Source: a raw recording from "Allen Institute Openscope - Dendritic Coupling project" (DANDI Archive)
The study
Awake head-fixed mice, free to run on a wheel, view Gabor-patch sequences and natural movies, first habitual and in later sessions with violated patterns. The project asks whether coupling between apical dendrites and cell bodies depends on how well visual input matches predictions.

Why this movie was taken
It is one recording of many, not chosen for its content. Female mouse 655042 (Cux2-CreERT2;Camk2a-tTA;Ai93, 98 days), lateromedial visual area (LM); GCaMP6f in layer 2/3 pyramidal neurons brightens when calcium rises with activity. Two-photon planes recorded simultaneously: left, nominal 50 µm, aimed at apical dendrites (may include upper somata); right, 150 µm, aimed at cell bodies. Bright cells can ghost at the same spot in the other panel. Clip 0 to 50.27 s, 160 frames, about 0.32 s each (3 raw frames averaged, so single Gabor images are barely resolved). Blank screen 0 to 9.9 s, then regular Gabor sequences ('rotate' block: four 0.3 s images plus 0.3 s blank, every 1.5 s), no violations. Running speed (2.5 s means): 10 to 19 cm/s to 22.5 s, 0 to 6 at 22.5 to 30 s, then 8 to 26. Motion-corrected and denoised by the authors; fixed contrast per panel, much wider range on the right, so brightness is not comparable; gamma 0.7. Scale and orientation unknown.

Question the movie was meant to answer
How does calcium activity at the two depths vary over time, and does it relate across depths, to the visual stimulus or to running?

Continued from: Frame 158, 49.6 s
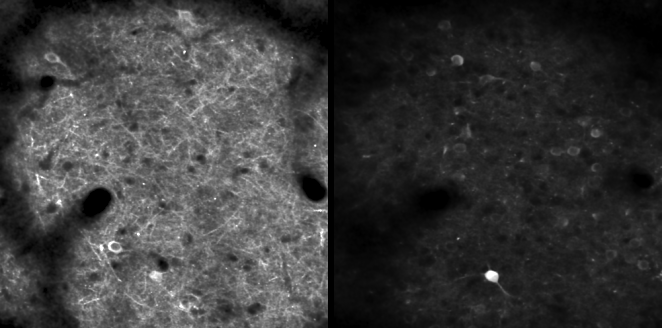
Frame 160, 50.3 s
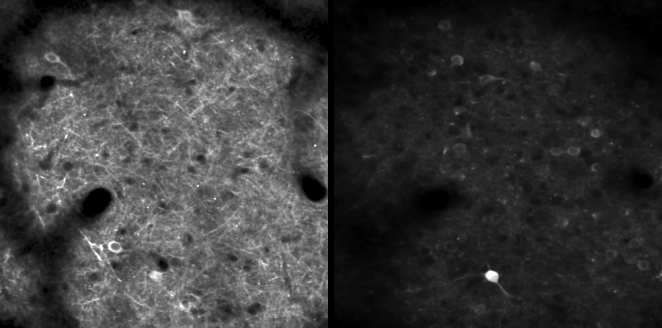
The branched dendrite beside the shallow ring-shaped soma becomes active again, as it did near 37.0 s. Its straight shaft and side branch, faint at 49.6 s, brighten together by 50.0 s and stay bright at 50.3 s, while that soma stays steady. The side branch now reaches the spot that was already bright at 49.6 s. That spot has also flared when this dendrite stayed dim, so it could be a bouton touching it, or a place where local calcium entry precedes wider spread.

Near the tissue edge, activity passes between branches. One piece dims by 50.0 s as an L-shaped piece and a curved neighbour brighten; both then ease slightly by 50.3 s. Such staggering suggests several cells or local dendritic events, not one spike invading a whole tuft. The short deep process below the edge also peaks at 50.0 s and is lower at 50.3 s, in step with the L-shaped piece. The shallow plane directly above it barely changes, so it is not a ghost, and a link to these branches gains some support.

The repeatedly active deep soma keeps clearing calcium while a smaller neighbour brightens and peaks at 50.0 s. These rises come late in the sequence that should begin near 48.9 s, during running, but neither has recruited activity reliably, and no connection across depths has been demonstrated.

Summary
Layer 2/3 pyramidal neurons in LM combine local, visual and feedback inputs. Spikes or dendritic events let calcium in, and it is cleared within a few frames in fine branches and, after a brief event, in some somata too. Activity was sparse and mostly staggered. During the blank, a deep arbor and several faint somata lit up together (1.6 to 1.9 s), then other somata and a straight shallow dendrite (2.2 to 3.2 s). After the Gabors began at 9.9 s, most deep somata stayed dim. One deep neuron, already active at 8.2 s, peaked at 12.0, 13.3, 16.4, 17.4, 21.8, 29.1, 32.6, 37.3, 40.2, 43.3 and 49.0 s. The shallow plane showed brief, multi-branch events at 29.7, 37.0 and 43.0 s and branch activity near the tissue edge and beside the ring-shaped soma from 49.3 to 50.3 s. One intensely bright soma was steady until it brightened briefly at 48.7 to 49.0 s.

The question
The movie answers partly. Calcium varies sparsely and mostly asynchronously at both depths, with occasional shared bursts (1.9, 37.0 and 43.0 s).

A depth relation is supported for one pair. A small deep process and three offset shallow spots rose and fell together at 13.0, 16.8, 47.1 and 48.4 s, and weakly at 20.9 s (correlation about 0.9, against at most 0.24 after shifting one trace in time). No connecting branch is visible. Weaker candidates are a second spot pair at 41.1 s, a deep soma and shallow segment at 38.3 to 38.6 s, and a deep process below the edge branches at 49.6 to 50.3 s. The main deep soma had no demonstrated dendritic partner; its shallow ring was probably a ghost. In layer 5 of V1, by contrast, tuft events almost always had a somatic counterpart (PMC6974354).

Visual locking was not shown. The main soma peaked 0.4 to 0.8 s after four successive onsets (12.0 to 16.4 s) but later lost that timing. Over the clip, new events began no more regularly within the 1.5 s cycle than shuffled events. Running was not clearly related: new events were about as frequent when the mouse was slow (22.5 to 30 s) as in faster stretches, which were themselves both quieter and busier. A uniform baseline rise of 2 to 3% at both depths towards 30 s fell as running resumed and may be blood volume or focus rather than firing. Weak effects would need averaging over many trials.

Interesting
1. The intensely bright soma is functional. Here it brightened by about a fifth at its unclipped edge at 49.0 s, and in another recording from the same day, during natural movies, what appears to be the same soma fired several large transients into its dendrites. Its shallow ghost is filled to the centre, so the nucleus may contain indicator, which elsewhere goes with altered calcium signals (PMC9699699). I am fairly confident that it responds, less so that it is healthy. Unclipped traces across both stimuli, with nuclear-to-cytoplasmic signal, would test this.

2. The deep process and its three shallow spots could be one apical dendrite or one axon crossing both planes. I am moderately confident that they share a cell; their offset rules out simple ghosting, but the pair was picked out by eye. Whole-session correlation against time-shifted controls, plus a z-stack tracing the process, would test it.

3. The branched dendrite beside the shallow soma lit up at 37.0 and 50.0 s while that soma stayed steady. A spot its side branch reaches was bright just before the second event, but it also flared without the branch near 18.7, 25 and 45 s. A separate bouton is therefore at least as likely as local calcium spreading into the branch, and confidence is low. Faster imaging of the spot, branch and traced parent soma, with NMDA receptors blocked, would help.

